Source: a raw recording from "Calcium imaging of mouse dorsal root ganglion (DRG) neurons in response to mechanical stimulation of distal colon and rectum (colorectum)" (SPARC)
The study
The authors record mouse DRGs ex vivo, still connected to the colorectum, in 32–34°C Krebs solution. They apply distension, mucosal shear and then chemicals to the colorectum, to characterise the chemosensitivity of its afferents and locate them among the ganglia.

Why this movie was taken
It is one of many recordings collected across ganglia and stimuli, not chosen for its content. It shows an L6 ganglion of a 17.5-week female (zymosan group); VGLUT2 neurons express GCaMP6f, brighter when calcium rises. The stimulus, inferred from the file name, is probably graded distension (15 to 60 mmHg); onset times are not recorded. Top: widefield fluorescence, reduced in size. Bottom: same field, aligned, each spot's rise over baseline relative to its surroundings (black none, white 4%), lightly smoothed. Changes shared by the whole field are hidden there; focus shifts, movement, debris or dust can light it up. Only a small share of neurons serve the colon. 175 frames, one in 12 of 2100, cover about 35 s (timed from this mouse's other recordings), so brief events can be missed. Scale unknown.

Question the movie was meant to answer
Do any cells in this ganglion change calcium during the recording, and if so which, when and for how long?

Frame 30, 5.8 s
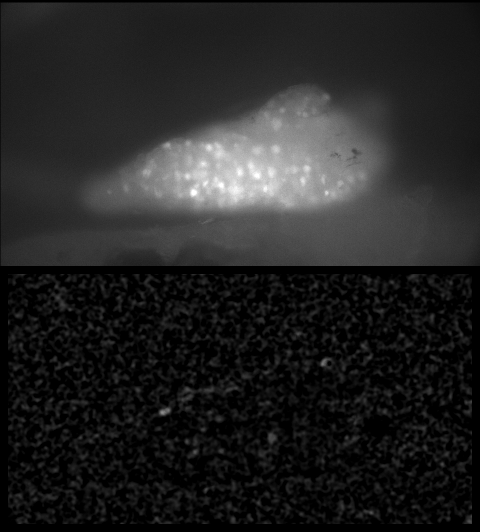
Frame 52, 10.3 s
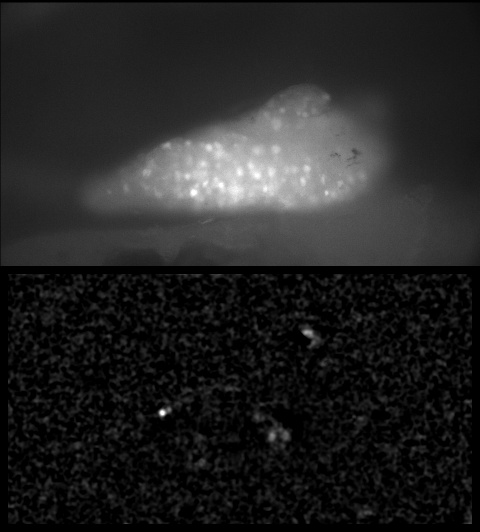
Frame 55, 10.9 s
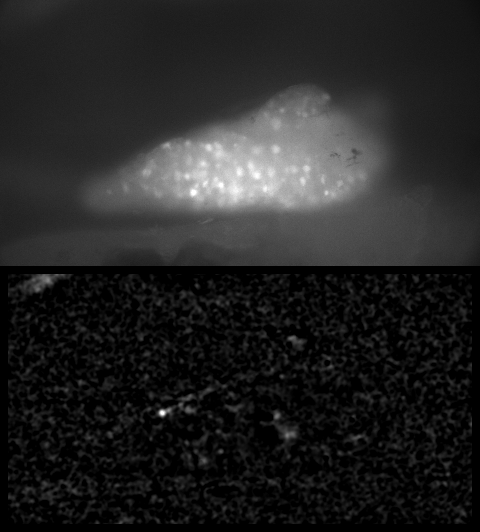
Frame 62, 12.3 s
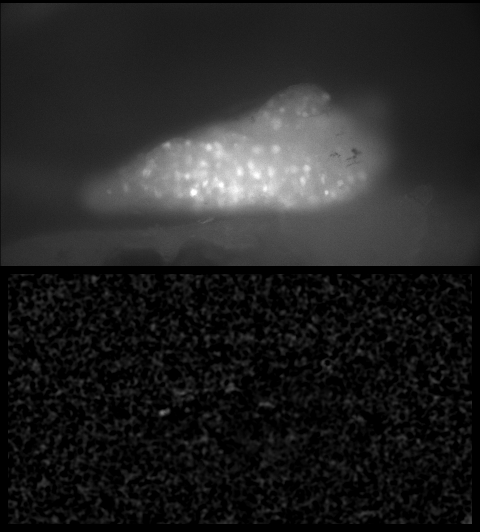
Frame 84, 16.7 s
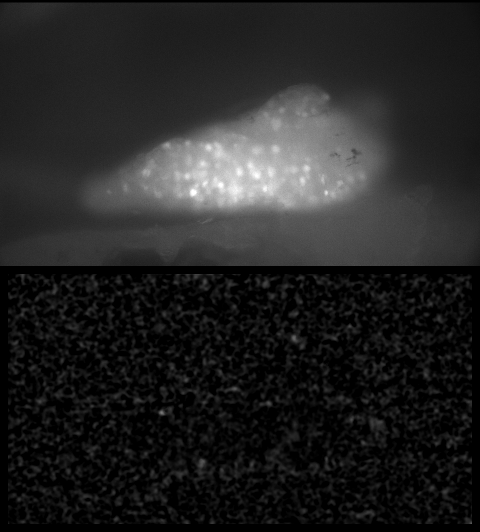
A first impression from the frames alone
Brief rise at all four displacement onsets, fading while the tissue is still held: possible phasic stretch response on top of spontaneous firing. The notes measured rises at 5.4-5.6, 12.5-12.9, 18.9-19.3 and 25.5 s, one at each outward jump, and could not separate firing from movement. A static displacement signal should last about 5 s and drop on return, as the lower-margin row does in the fourth step. This spot instead fades within about 1-2 s while the ganglion is still displaced, and the returns bring no new rise. Rapidly adapting mechanosensitive afferents are known to fire mainly at stimulus onset, so the spot may combine ongoing activity with an onset response. That it is a colorectal afferent is inference, and chance overlap with spontaneous bursts is possible.

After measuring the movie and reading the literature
Neuron flashes as each gut stretch begins
One small spot at the ganglion's edge gave a brief, spike-sized calcium flash within about a fifth of a second of 4 of 4 probable gut-stretch steps, but it also flashes without any stimulus and did so at only 1 of 4 steps in a blurrier second recording, so a link to stretch is suggested and not proven.

At 4 of 4 displacement onsets in this movie one small spot at the ganglion's upper margin brightens and then fades. The test that would settle the cause, an in-focus repeat with the valve log, could not be run, and the available distension repeat, which is defocused, shows a clear round event at only 1 of 4 onsets.

The black border of the raw panel records four steps of about 5 s, matching the published protocol of 15-60 mmHg. A sustained responder at the right edge follows steps 2-4, which supports distension; pressures are inferred.

Registered raw pixels rise 3.3-4.8 % at the four onsets, while 42 other margin points stay near zero. Processing could mislead here: without sub-pixel correction steps 1-3 persist, but step 4 nearly vanishes (0.4 %). A local model of the unresampled frames that allows shift, blur and brightness recovers all four rises, with 0 of 26 controls comparable. The bottom panel's display or smoothing did not create the signal. One frame in 12 was kept, so timing is good only to 0.2 s and brief events may be missed.

The first reader's phasic receptor is not needed. Six transients of this spot in the shear recording, mostly away from any onset, have similar height and half-decay, close to the authors' single-spike calibration. The fade is therefore probably the indicator. The cell also fires again within three of four holds.

Whether stretch drives it is less certain. Onset coincidence gives p=0.011 on a trimmed event list, 0.029-0.08 on the automatic one, and 0.006 for amplitude, all uncorrected for choosing this spot. I first counted 10 of 11 event starts within the holds; under a strict mask and automatic list it is 8 of 13, p=0.45, so no preference for holds is shown. The shear onset coincides with 1 of 6 large events, and that too fails with the automatic list. Firing before any stimulus in the other recordings shows background activity.

I put stimulus-triggered firing at about 0.5 and chance at 0.4. What is seen is a local, cell-sized calcium signal and its timing; spikes, colorectal target and cause are inferred.

The nearest paper opened, PMC6513768, already says colorectal afferents give only a few spikes to seconds-long threshold stimuli. A review ties rapid adaptation mainly to mesenteric splanchnic afferents. If truly stretch-driven, this is most simply a low-threshold muscular or muscular-mucosal afferent with background firing. What would be new is onset timing in one cell. The full-rate stack, with steps repeated in random order at this focus, would decide it.

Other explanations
1. Chance overlap of spontaneous events with four jumps (about 0.4). For: fires without stimulus in three recordings; uncorrected p of 0.006-0.08; the other movies do not replicate. Against: four of four onsets, with close timing.
2. Movement or focus artefact (about 0.06). For: step 4 depends on sub-pixel correction; an edge crescent at step 4; displacement, focus, soma and trend explain 35 % of variance and trim rises to 1.1-3.1 %. Against: the local shift-and-blur model keeps all four rises, margin controls are flat, returns show no mirror change, decay outlasts the 1-frame overshoot.
3. Purely phasic mechanoreceptor, the first reader's idea (about 0.04). For: onset timing. Against: it fires again in three of four holds and its fade equals that of other events.

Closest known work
Nearest opened: PMC6513768 (passages and Results/Discussion): 791 afferents, mostly L6; says colorectal afferents give 'only a few action potential spikes' to seconds-long threshold stimuli. Left as new: only the timing of one cell's events to four onsets, unproven.
PMC7991386 (opened, not every section): same lab, device and protocol; LT-muscular cells answer all four steps and muscular-mucosal cells also answer shear. The cell would fit one of those if driven by stretch. Differs: no onset locking or background firing in the passages read.
PMC6288476 (opened, passages; review): pelvic muscular afferents adapt more slowly than splanchnic; mesenteric (splanchnic) ones often adapt rapidly.
PMC4676135 (opened, passages): multiunit rat colonic afferents have low irregular spontaneous activity and distension raises firing.
PMC5298880, PMC12401814, PMC10894664: search results only, not opened.

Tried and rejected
Withdrawn: that the cell fires preferentially during holds and is nearly silent between them, and that the shear onset replicates the effect; both failed with the untrimmed list.
Static displacement artefact: rejected by margin points, returns and the local model. Movement overshoot: about 1 frame, too brief. Bottom-panel smoothing: raw pixels give the same onsets. Interpolation: steps 1-3 survive without it (2.2-4.7 %), step 4 only with motion modelled. Bleed from the neighbouring soma: it dims with displacement, the opposite sign. Some other sites (222,205; 159,195; 363,176) have equally low onset p but rise progressively with step size, as displacement would, so p alone does not prove a cell. Linear regression is indecisive because its regressors share the step timing. Positive control: the method sees the sustained responder at (378,160).

